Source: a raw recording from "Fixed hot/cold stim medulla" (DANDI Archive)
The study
Live larval zebrafish are imaged by two-photon microscopy while the water flowing past them is warmed and cooled, to ask how neurons of the medulla (hindbrain) represent hot and cold.

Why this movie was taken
It is one of many optical planes recorded one after another, each during its own run of the same roughly 18 min temperature sequence. This is plane index 11 of fish 62 (5 days post fertilisation, nac -/-; Elavl3-H2B:GCaMP6s), aimed at the medulla; neighbouring regions may be included. Single grey panel: each small spot is a neuronal nucleus, brighter when its neuron is active. Approximate temperatures: 24.6 °C to 43 s; cooling to 20.6 by 86 s; stepwise warming to 23.8 (113 s), 27.9 (170 s) and 30.8 (225 s); near 30.7 to 313 s; cooling to 20.7 by 425 s, then 19.3 by 506 s; warming to 23.8 (555 s), 25.1 (635 s) and 29.9 (674 s); near 30.2 to 745 s; cooling to 26.1 (815 s), 24.4 (879 s), 20.5 (930 s) and 19.3 (978 s); 26.0 at 1019 s; 25.3 at 1057 s; 26.4 at 1068 s. Frames are 6.3 s averages (15 raw frames), hiding faster events; 0.893 µm per pixel, fixed contrast, no motion or bleaching correction. Focus may drift; orientation may be rotated or mirrored.

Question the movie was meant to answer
Does the fluorescence of nuclei in this plane change with water temperature, and if so where, when and in which direction?

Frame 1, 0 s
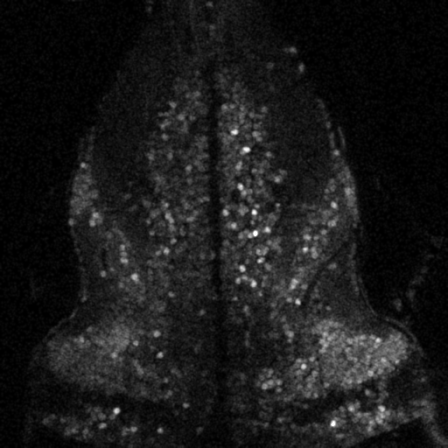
This is the hindbrain of a live 5-day-old zebrafish, cut in an optical plane that keeps its two mirrored halves in view. Elavl3 drives nuclear GCaMP6s in most neurons, so each spot is a nucleus whose brightness follows calcium entering as the neuron fires. Nuclear calcium and this slow sensor lag spiking by seconds. Neurons crowd in columns beside the nucleus-free midline and along the lateral margins; the dark zones between are probably neuropil, where axons and dendrites meet. The hindbrain narrows toward what is probably the spinal cord; at the broad opposite end, densely packed small nuclei probably belong to the cerebellum, with midbrain perhaps beyond a dark gap.

In other work on larval zebrafish, heat-sensing trigeminal neurons feed hindbrain circuits that compute temperature level and change and adjust swimming. Here, warming and cooling will test which medullary neurons follow heat, cold or their rate of change.

The water is now about 24.6 °C, before any deliberate change. Most nuclei are dim, while a scattered minority, especially in one medial column, shine strongly, consistent with ongoing activity or higher sensor expression. That column outshines its partner, but a tilted plane could explain this; one frame cannot reveal thermal tuning.

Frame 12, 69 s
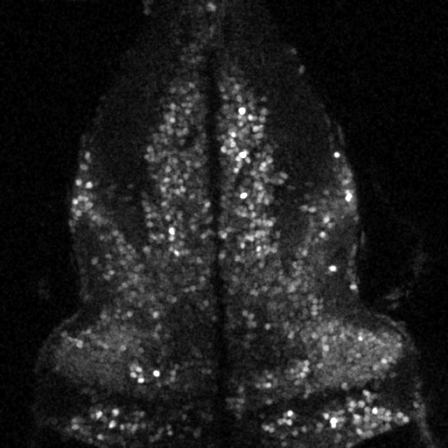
Neurons on both sides of the medulla have just become more active, about 20 s into the first cooling, with the water near 23 to 22 °C. Through 57 s the medial columns stay mostly dim. At 63 s many of their nuclei brighten together, and by 69 s the mean signal in the spinal half of the already brighter column is up by about two thirds and in its partner by about half. One lateral cluster, a few cells beside the cerebellum and the probable midbrain nuclei also brighten, while the dense cerebellar field changes little so far. Nuclei at the spinal end appear with the first step and some column cells are rearranged, so the tissue probably moved as the burst began. The further rise from 63 to 69 s, in nuclei that hold their places, is the better evidence for calcium.

The delay after cooling began could reflect sensor lag, or neurons needing a sufficient drop in temperature. Such abrupt, widespread recruitment could equally be a swim or arousal burst, perhaps triggered by cold; repeated cooling must separate these.

The first frame caught a slightly different plane, replaced by 13 s, so its bright nuclei cannot serve as the baseline for these cells.

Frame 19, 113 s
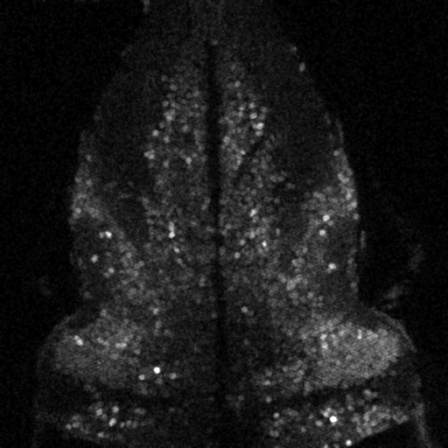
The medullary population fires in bouts during the cold, on top of a slower rise in other regions. The medial columns partly quiet by 75 s, then brighten together at 82 s, more strongly than before, with the water near its 20.6 °C minimum. The lateral clusters, a paired group beside the cerebellum and probable midbrain cells join in. Separate bursts during one smooth cooling suggest shared swim or arousal drive, perhaps made likelier by cold. Spinal-end nuclei appear in the same frame, so a small tissue movement probably adds to this burst.

The cerebellar halves follow a smoother course: they climb about 20% through the cooling, peak near 88 s, when their brightest nuclei stand well above the field, and fall back as the water rewarms. With little change in the neuropil, this suggests cold-linked activity and not general brightening.

From 88 s the columns fade, except for a weaker rise at 101 s, and by 113 s, at about 23.8 °C, most nuclei are dim. That fits cold drive being withdrawn, though the sensor's slow decay after the last burst would look similar at first.

A few lateral nuclei on one side instead stand out from about 101 s, making them tentative candidates for warming responses.

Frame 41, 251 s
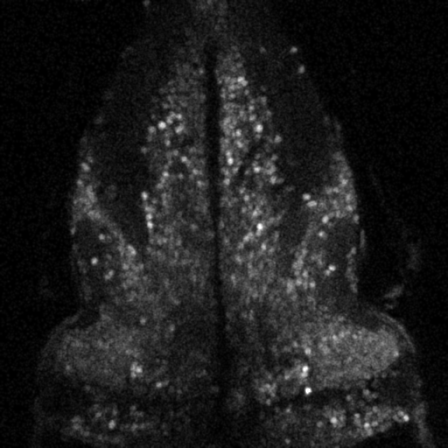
The medullary columns burst without any cooling, so the bouts cannot be cold-specific. At 126 s and more strongly at 138 s, with the water held near 23.9 °C, many medial nuclei on both sides light up for about one frame, most intensely in the previously brighter column, joined by spinal-end, cerebellar-margin and probable midbrain cells. These bursts are weaker than the one at 82 s. Nuclei are also rearranged at each of these steps, so the tissue moved as they fired and resampling probably enlarges them. Shared swim or arousal drive would explain both.

From 163 to 232 s the columns are mostly quiet while the water warms from about 27 to 30.8 °C; they do not track heat level.

A small set of lateral neurons on the brighter side behaves differently. Two neighbours strengthen in place from 188 s, are brightest at 207–213 s as warming resumes from 28 °C, and are weaker by 226 s. They are candidates for a response to rising temperature. One nucleus just outside the brighter column is bright at 138, 157, 207 and 226 s but dims between, so it is a weaker candidate.

By 251 s, in steady heat, the columns look somewhat brighter, but smeared, rearranged nuclei show that the tissue moved, and new cells entering the plane could explain much of the gain.

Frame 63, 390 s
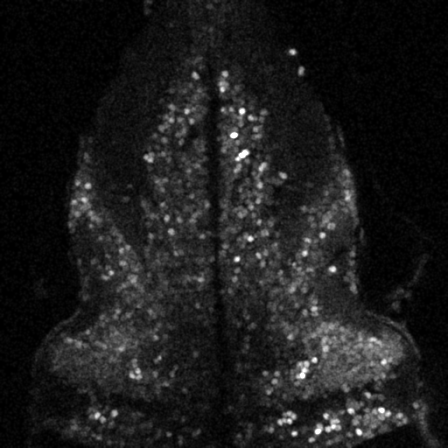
The medulla stays subdued through the steady heat, then is recruited again as the water cools. The columns dim at 276 s, fluctuate modestly, and are quiet again at 346–358 s, so heat level alone does not drive them. By 364 s, about 50 s after cooling began and near 27 °C, many nuclei in both columns brighten, together with lateral and probable midbrain cells, and they stay raised to about 377 s. The first cooling recruited cells near 23 °C, so a fixed cold threshold fits poorly. A response to falling temperature, or arousal made likelier by change, fits better, although a burst also came at a steady 24 °C.

By 390 s most column cells have faded, but a few medial nuclei on the brighter side stay intense, and probable midbrain cells on that side remain strongly active with scattered cerebellar cells. These may be cooling-driven neurons outlasting the shared burst. The lateral clusters and cerebellar halves have also begun to climb. Nuclei look sharper and somewhat rearranged from about 358–364 s, so refocusing may contribute to the onset, though after 377 s cells hold their places.

One medial nucleus toward the cerebellum stays bright from 276 s through both heat and cooling, arguing against simple heat tuning.

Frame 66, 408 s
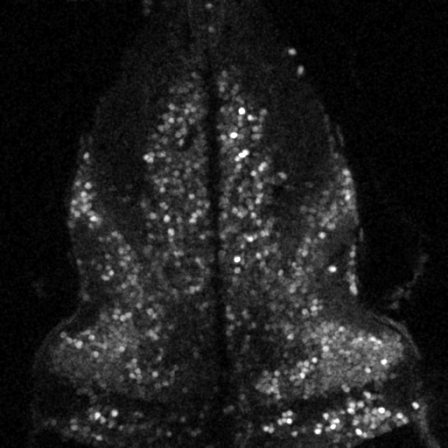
The few medial neurons that outlasted the shared burst stay active as the water cools from about 24.5 to 22.5 °C, and other regions now climb with them. On the brighter side, several nuclei in the spinal half of the column hold their places and remain near the brightest shown throughout, as do many probable midbrain cells. Sustained firing fits a cooling or cold response better than the slow decay of GCaMP6s after one burst, though ongoing activity unrelated to temperature remains possible.

The growing activity elsewhere is largely genuine. Between 396 and 408 s the same nuclei can be followed from frame to frame, and within that fixed pattern cells brighten along both cerebellar margins, in the lateral clusters and in the medial column on the dimmer side. A slow rise in place, spread over several frames, fits neurons recruited progressively by cooling better than one shared swim burst. Cells at the spinal tip of the columns dim at the same time, so these neurons do not all move together; a small tilt of the plane could also contribute there.

The cerebellar rise may reflect thermal input, or motor and arousal signals that cold makes stronger.

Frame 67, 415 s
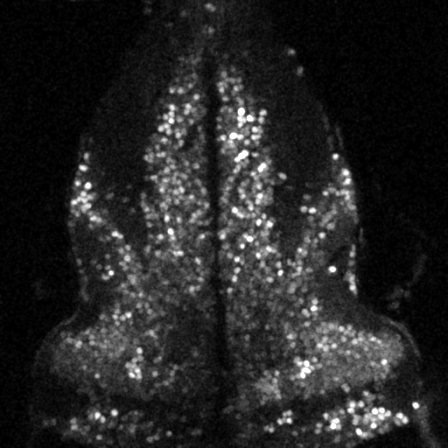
The medulla fires its strongest shared burst so far late in this cooling, with the water near 21.8 °C. Within one 6 s step, neurons brighten along both medial columns, nearly doubling the mean signal of their spinal halves, together with lateral cells and the paired group beside the cerebellum. Many spinal-half nuclei that were dim at 408 s brighten in place among unmoved landmark cells, so calcium entry accounts for much of the gain.

Some resampling accompanies it: the ring of nuclei around a dim medial patch fades and a few lateral nuclei newly appear, as if the tissue shifted a little as the cells fired.

The first cooling also had a strong burst near 21 °C, so cold, or prolonged cooling, may make bouts likelier. The same cell groups joined the burst at a steady 24 °C, however, which favours shared swim or arousal drive over a dedicated cold code for these cells. The medial neurons that were already active stay bright and remain the better cooling candidates.

The cerebellar halves rise further, and are now roughly 40–50% above their level at the start of cooling. They add only about a tenth during the burst itself, so most of their gain follows the cooling and not this one event.

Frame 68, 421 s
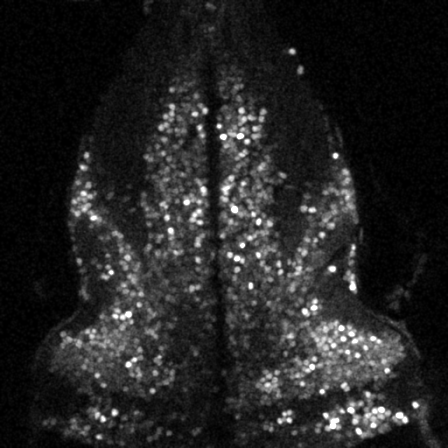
The burst in the medial columns is ending while the tissue shifts in depth, so little of the change in the columns can be read as a cold response. With the water near 21.1 °C, many spinal-half nuclei dim, including cells along the outer edges of both columns, which fits calcium decaying after a shared burst. The intense cells of the brighter column's spinal half also vanish here, but a new arrangement of nuclei has replaced them, so they were probably lost from the plane and did not necessarily fall silent.

At the same time, nuclei appear on both sides of the midline where little was resolved at 415 s, and the far spinal end fades. True recruitment of midline neurons remains possible.

Bright, well-spaced nuclei stand out more strongly in one cerebellar half, and both halves gain roughly a tenth. Cells along that cerebellar margin were already rising in place before the shift, so this is probably continued cold-linked recruitment seen in a slightly altered plane.

The paired group beside the cerebellum is rearranged, so its brightening at 415 s may have been partly resampling. Probable midbrain cells on one side stay bright, consistent with either sustained cooling drive or ongoing activity.

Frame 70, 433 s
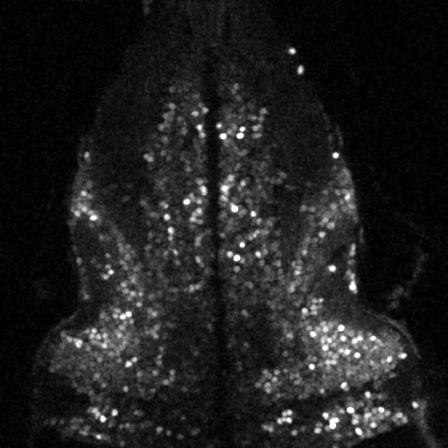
The shared burst in the medial columns dies away while the cerebellum and lateral hindbrain stay raised in the cold, near 20.6 °C. Across both columns, many nuclei dim by 427 s and further by 433 s. Landmark cells hold their positions, so this is mostly calcium clearing from nuclei. A decline over roughly 10 s fits the slow decay of nuclear GCaMP6s once firing drops. Cold alone therefore does not keep the burst going.

The cerebellar halves do not decay with it: their mean signal stays near its peak, about 1.5 to 1.6 times the level at the start of cooling, and bright nuclei stay distinct within them. The lateral cluster on one side softens but also remains well above its warm level. Persistent activity here separates a slow, cold-linked component from the brief shared burst, although direct thermal input and sustained arousal or motor drive cannot be told apart.

A sparse set near the midline on both sides stays bright, including the cells that appeared at 421 s. Their persistence fits sustained firing, cold-driven or not, or simply high sensor expression. Probable midbrain cells on one side also persist.

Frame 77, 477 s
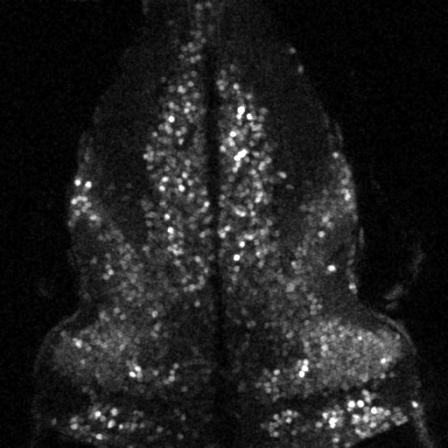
The medulla fires another shared burst in the coldest water so far, near 19.9 °C, after about 40 s without one. Between 471 and 477 s, neurons brighten in both medial columns, most strongly in the spinal halves, together with the paired group beside the cerebellum. Nuclei mostly keep their positions across this step, so calcium entry explains much of the rise. Cells near the spinal end appear with them. Because cooling is now slow, a rapid fall in temperature is not required; cold-promoted arousal or swimming, or spontaneous bouts, remain possible.

Before this, two slower changes overlap. From about 440 s the plane drifts gradually: the bright midline nuclei disappear and the spinal-half cells of the brighter column return, so the loss of the midline cells says little about cold tuning. Meanwhile the cerebellar halves decline by about a fifth from their peak, with many bright nuclei fading step by step, yet they remain above their warm level. That decline in still colder water fits adaptation, or a response to how fast temperature falls, though the drift may exaggerate it.

The lateral cluster on one side and probable midbrain cells stay raised throughout, as sustained cold-linked activity would predict.

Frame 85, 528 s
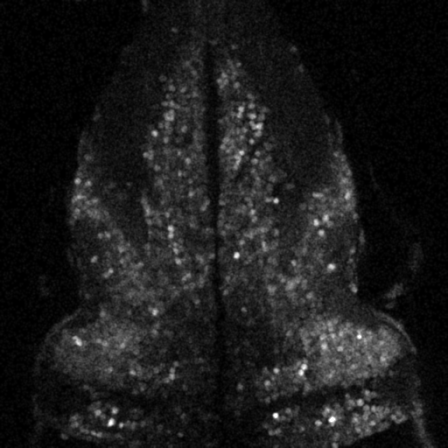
The medulla fires a second strong bout near the cold extreme, then quiets as rewarming begins. After the 477 s burst, neurons dim in both medial columns by 484 s, brighten again at 490 s about as strongly as before, and fade from 496 to 503 s. They are fading as the water reaches 19.3 °C and stay subdued at 528 s, near 21 °C.

Two local groups go their own way near the minimum. A short chain along the outer edge of the dimmer column brightens by 503 s while its neighbours fade, then loses signal by 521 s. Several separate nuclei in the cerebellar half on that side flare at 496–503 s, while the opposite half keeps declining. Either might respond to the deepest cold, but one brief episode is weak evidence.

A pair of neurons in the middle of the dimmer column stays intense throughout the cold and drops to about half by 534 s, just after this interval's end, so at 521–528 s it is only beginning to fade.

The lateral cluster, cerebellum and probable midbrain cells also fall, mostly between 509 and 528 s, as the water warms. Nuclei largely keep their places until 521 s, so withdrawal of cold drive is likely; softer nuclei at 528 s suggest a depth shift that may exaggerate the last step.

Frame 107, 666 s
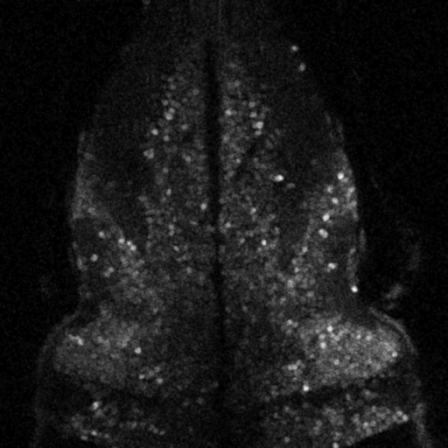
Medullary neurons pulse repeatedly while the water lingers near 24 to 25 °C, then quiet as warming steepens, when a few lateral neurons rise instead. Both columns brighten at 547, 565, 584, 603–609 and 628–635 s, roughly every 19 s, each time fading within one or two frames. The cerebellum and lateral clusters hardly join, unlike in the cold bursts. Each pulse brings spinal-end nuclei into view and rearranges the column, so the tissue alternates between two depths. Rhythmic swims could drive both firing and movement, but movement alone could produce much of the flicker.

After 635 s the columns stay quiet through the ramp to about 29 °C. The neuron just outside the brighter column strengthens at 635 s, when steep warming has barely begun, and fluctuates through 666 s, so its link to warming is weak.

The clearer warming candidates are three lateral neurons on the brighter side. They are faint at 622 s, strengthen in place from 653 s and are bright at 660–666 s. Two of them were also brightest at 207–213 s in the first warming, in the same arrangement, so a response to rising temperature is now better supported.

Probable midbrain cells flicker with the pulses, without a clear thermal course.

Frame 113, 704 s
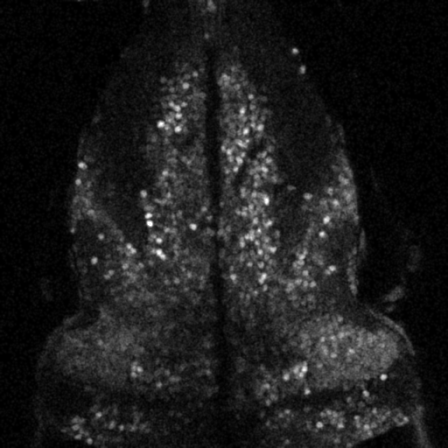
Medullary neurons fire in the medial columns although the water has settled near 30 °C, so bouts need no ongoing temperature change. The columns are quiet to 678 s; then, mostly between 685 and 691 s, many nuclei brighten on both sides, more modestly than in the cold bursts, and they stay raised to 704 s. Part of this is resampling as the tissue moved in depth. Calcium probably also rises: the dimmer column's spinal group and outer-edge chain dim at 697 s, then brighten again by 704 s. A swim or struggle, perhaps heat-promoted, could explain both movement and firing. The cerebellar halves stay at their lowest and do not join.

The outer-edge chain lies close to, but may not be the same as, the one active near 503 s, so it cannot settle deep-cold tuning.

The lateral neurons that rose during warming stay bright in their places through 697 s, about 20 s after the ramp ended, and are weaker by 704 s. In the first warming they also faded soon after their peak. This fits a response to warming, or to newly reached heat that adapts, better than a steady report of temperature. The neuron outside the brighter column fades from 672 s, but its earlier fluctuations make it less convincing.

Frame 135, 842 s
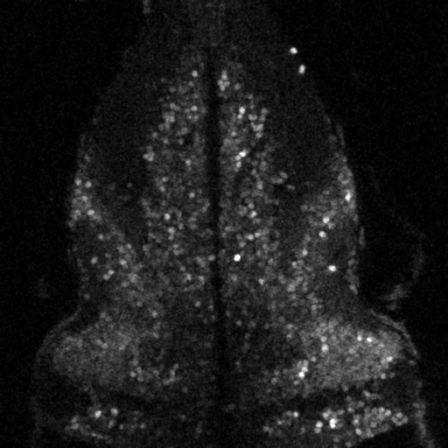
As cooling starts, the medulla is recruited again, and a few medial neurons stay active after the shared response fades. After the heat-period burst the columns fluctuate and dim at 748 s, consistent with heat level not sustaining them. By 773 s, near 28.6 °C, neurons brighten in both columns and laterally. Some nuclei are rearranged, so resampling contributes.

The stronger evidence comes next: in the spinal half of the brighter column, a few neurons are intense from about 792 s and hold their places and brightness to 823 s, while many column cells dim. They fall at 829 s, as cooling slows below 26 °C. They occupy the same positions as the group sustained at 364–408 s, so the response has now repeated in what appear to be the same cells, and fits falling temperature. Strong cells in that area at 547–572 s lay in a different plane and cannot be matched to them.

The lateral cluster on one side and the cerebellar half on the other climb modestly as the water cools, and separate cerebellar nuclei reappear. The plane drifts slowly back toward its earlier cold depth over the same period, so only part of this is secure.

One neuron beside the midline toward the cerebellum flares at 842 s after weaker, fluctuating signal, without clear thermal tuning.

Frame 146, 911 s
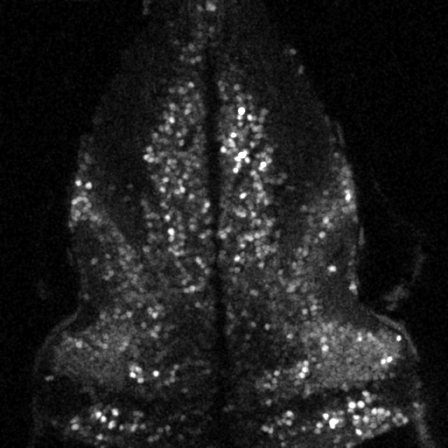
The medulla fires two shared bursts during this cooling, the second much the broader. At 854 s, near 25 °C with cooling slow, neurons flare mainly in the spinal half of the brighter column, then dim by 867 s. By 911 s, probably near 22 °C as cooling steepens, the same cluster flares again in place, now with many neurons in the dimmer column, lateral clusters, the paired group beside the cerebellum and probable midbrain. Strong late-cooling bursts have now recurred in all three coolings, supporting cold-promoted swimming or arousal, though bursts in warming and heat rule out cold specificity.

Two isolated cells at the tissue margin dim in both bursts as spinal-end nuclei appear. This suggests movement altered the plane, so resampling inflates both bursts.

Between them, a pair on the dimmer column's outer edge brightens in place from 886 to 898 s, ahead of the second burst, as do two medial nuclei toward the cerebellum from 880 s. They may follow falling temperature, but if the pair belongs to the earlier chain, its activity in heat argues against selectivity.

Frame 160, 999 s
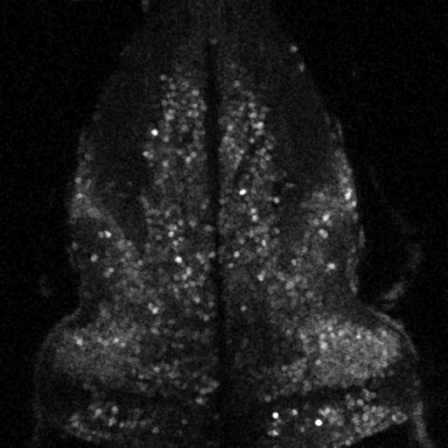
Medullary, lateral and cerebellar neurons stay active through the coldest water and decline as it rewarms. In the spinal half of the brighter column, the same neurons burst at 917, 930, 942–949, 967 and 986 s, softening between. These flares, shared with other medial cells and with spinal-end nuclei, fit recurrent swim or arousal drive, with some tissue movement.

Beneath the flares, the field of nuclei is stable enough to follow cells. The lateral clusters, both cerebellar halves, probable midbrain cells and many medial neurons remain well above their level at 24.5 °C from about 911 to 974 s, even between bursts. A pair in the middle of the dimmer column, rising since about 885 s, stays at the brightest shown through 974 s and loses about 40% by 993 s, with neighbouring nuclei still in place. The same pair was bright in both earlier cold periods, so it is the best candidate here for a response to cold itself.

The nucleus on that column's outer edge instead weakens by 955 s and is brighter again at 993 s during rewarming, so it does not follow cold level.

By 999 s, near 22.7 °C, all these regions are dimmer. The decline begins by 980 s in recognisable cells, but nuclei are rearranged at 999 s, so the last step is partly a depth shift.

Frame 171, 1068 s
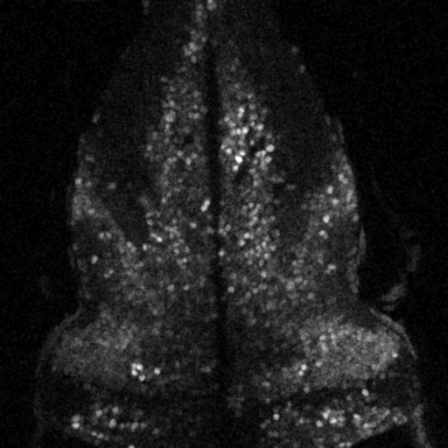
Medullary columns pulse again near 25 to 26 °C, while the regions that were raised in the cold stay low. At 1055 s both medial columns and the probable midbrain brighten; at 1062 s the columns are dim again, and at 1068 s they partly rebrighten, most strongly in the spinal half of the brighter column. The lateral cluster, cerebellar halves and paired group barely change across these steps, in contrast to the bursts in cold water. Deep cold is therefore not required for column pulses, but their company differs with temperature.

Every pulse, including smaller ones at 1005 and 1018–1030 s, comes with spinal-end nuclei entering view, and every dim frame, as at 1012, 1037–1049 and 1062 s, with their loss. The tissue is moving between depths, as it did at the similar temperature near 547–635 s. Swim or arousal firing could cause that movement, yet depth change alone could explain much of the pulsing.

The medial neuron I called untuned is lost by 1011 s, probably by leaving the plane. Beside the midline, a cell or pair bright in several frames fluctuates without clear thermal tuning.

With the water warming at 1068 s, the lateral neurons bright in the earlier warmings begin to strengthen, too late to judge.

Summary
Two kinds of activity overlap in this hindbrain. Brief bouts light both medial columns for a frame or two. They occur in cooling or cold water (63–69, 82, 364–377, 415, 477, 490, 854 and 911–986 s), in steady heat (691–710 s), and near 24–26 °C (126, 138, 547–635 and 1055 s). Those at 547–635 s recur about every 19 s and coincide with switches between two depths, so movement probably enlarges them. Under them runs a slower, cold-linked rise: lateral clusters, both cerebellar halves, probable midbrain cells and many medial neurons brighten in all three coolings, stay raised in cold water and fall as it rewarms. Few bright cerebellar or lateral nuclei appear near 30 °C. Focus drifts as temperature changes, so heat and cold frames often sample different cells.

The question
Yes, mainly toward the cold. Comparing times when the plane is nearly the same, 59 of 491 nuclei brighten by at least 30–40% in all three cold periods relative to about 24.5 °C, and only 2 clearly dim in both the first and third. They lie in both columns, laterally, in the cerebellum and in the midbrain strip. Neuropil changes far less than these cells, so general brightening cannot explain them. A pair in the dimmer column is the clearest: bright at 69–88, 421–515 and 904–980 s, and reduced on each rewarming. Some spinal-half medial neurons respond earlier in cooling (364–408 and 792–823 s), near 27–28 °C, and are better candidates for falling temperature. Warm responses are sparser: two lateral neurons on the brighter side peak at 207–213 s and again at 660–697 s, then fade in steady heat. Whether the cold rise is thermal input or cold-promoted arousal and swimming is not shown; in other work, zebrafish neurons often mix temperature and motor signals [PMC12151342].

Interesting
1. Bouts near 25 °C leave the cerebellum and lateral clusters almost unchanged, whereas bouts in the cold ride on raised activity there. Cold may switch the hindbrain into a different state, not just add bouts. I am fairly confident of the contrast, less of its cause. Tail recording, then paralysis with fictive motor recording, would separate temperature from movement.

2. The lateral neurons active in both warmings sit in the same small arrangement each time and fade soon after the ramp. They may signal warming or adapt to heat. Confidence is moderate, from two cells and two ramps; repeated ramps of different speed, with volumetric imaging, would test this.

3. Cerebellar nuclei that brighten in the cold stand out as separate cells from a fine, even field. The zebrafish cerebellum has Purkinje and granule cell layers [PMC10368569], and the bright cells could belong to either. Some rise in place at 396–408 s, so they are not merely a different depth. I am guessing at identity; Purkinje and granule markers would tell.

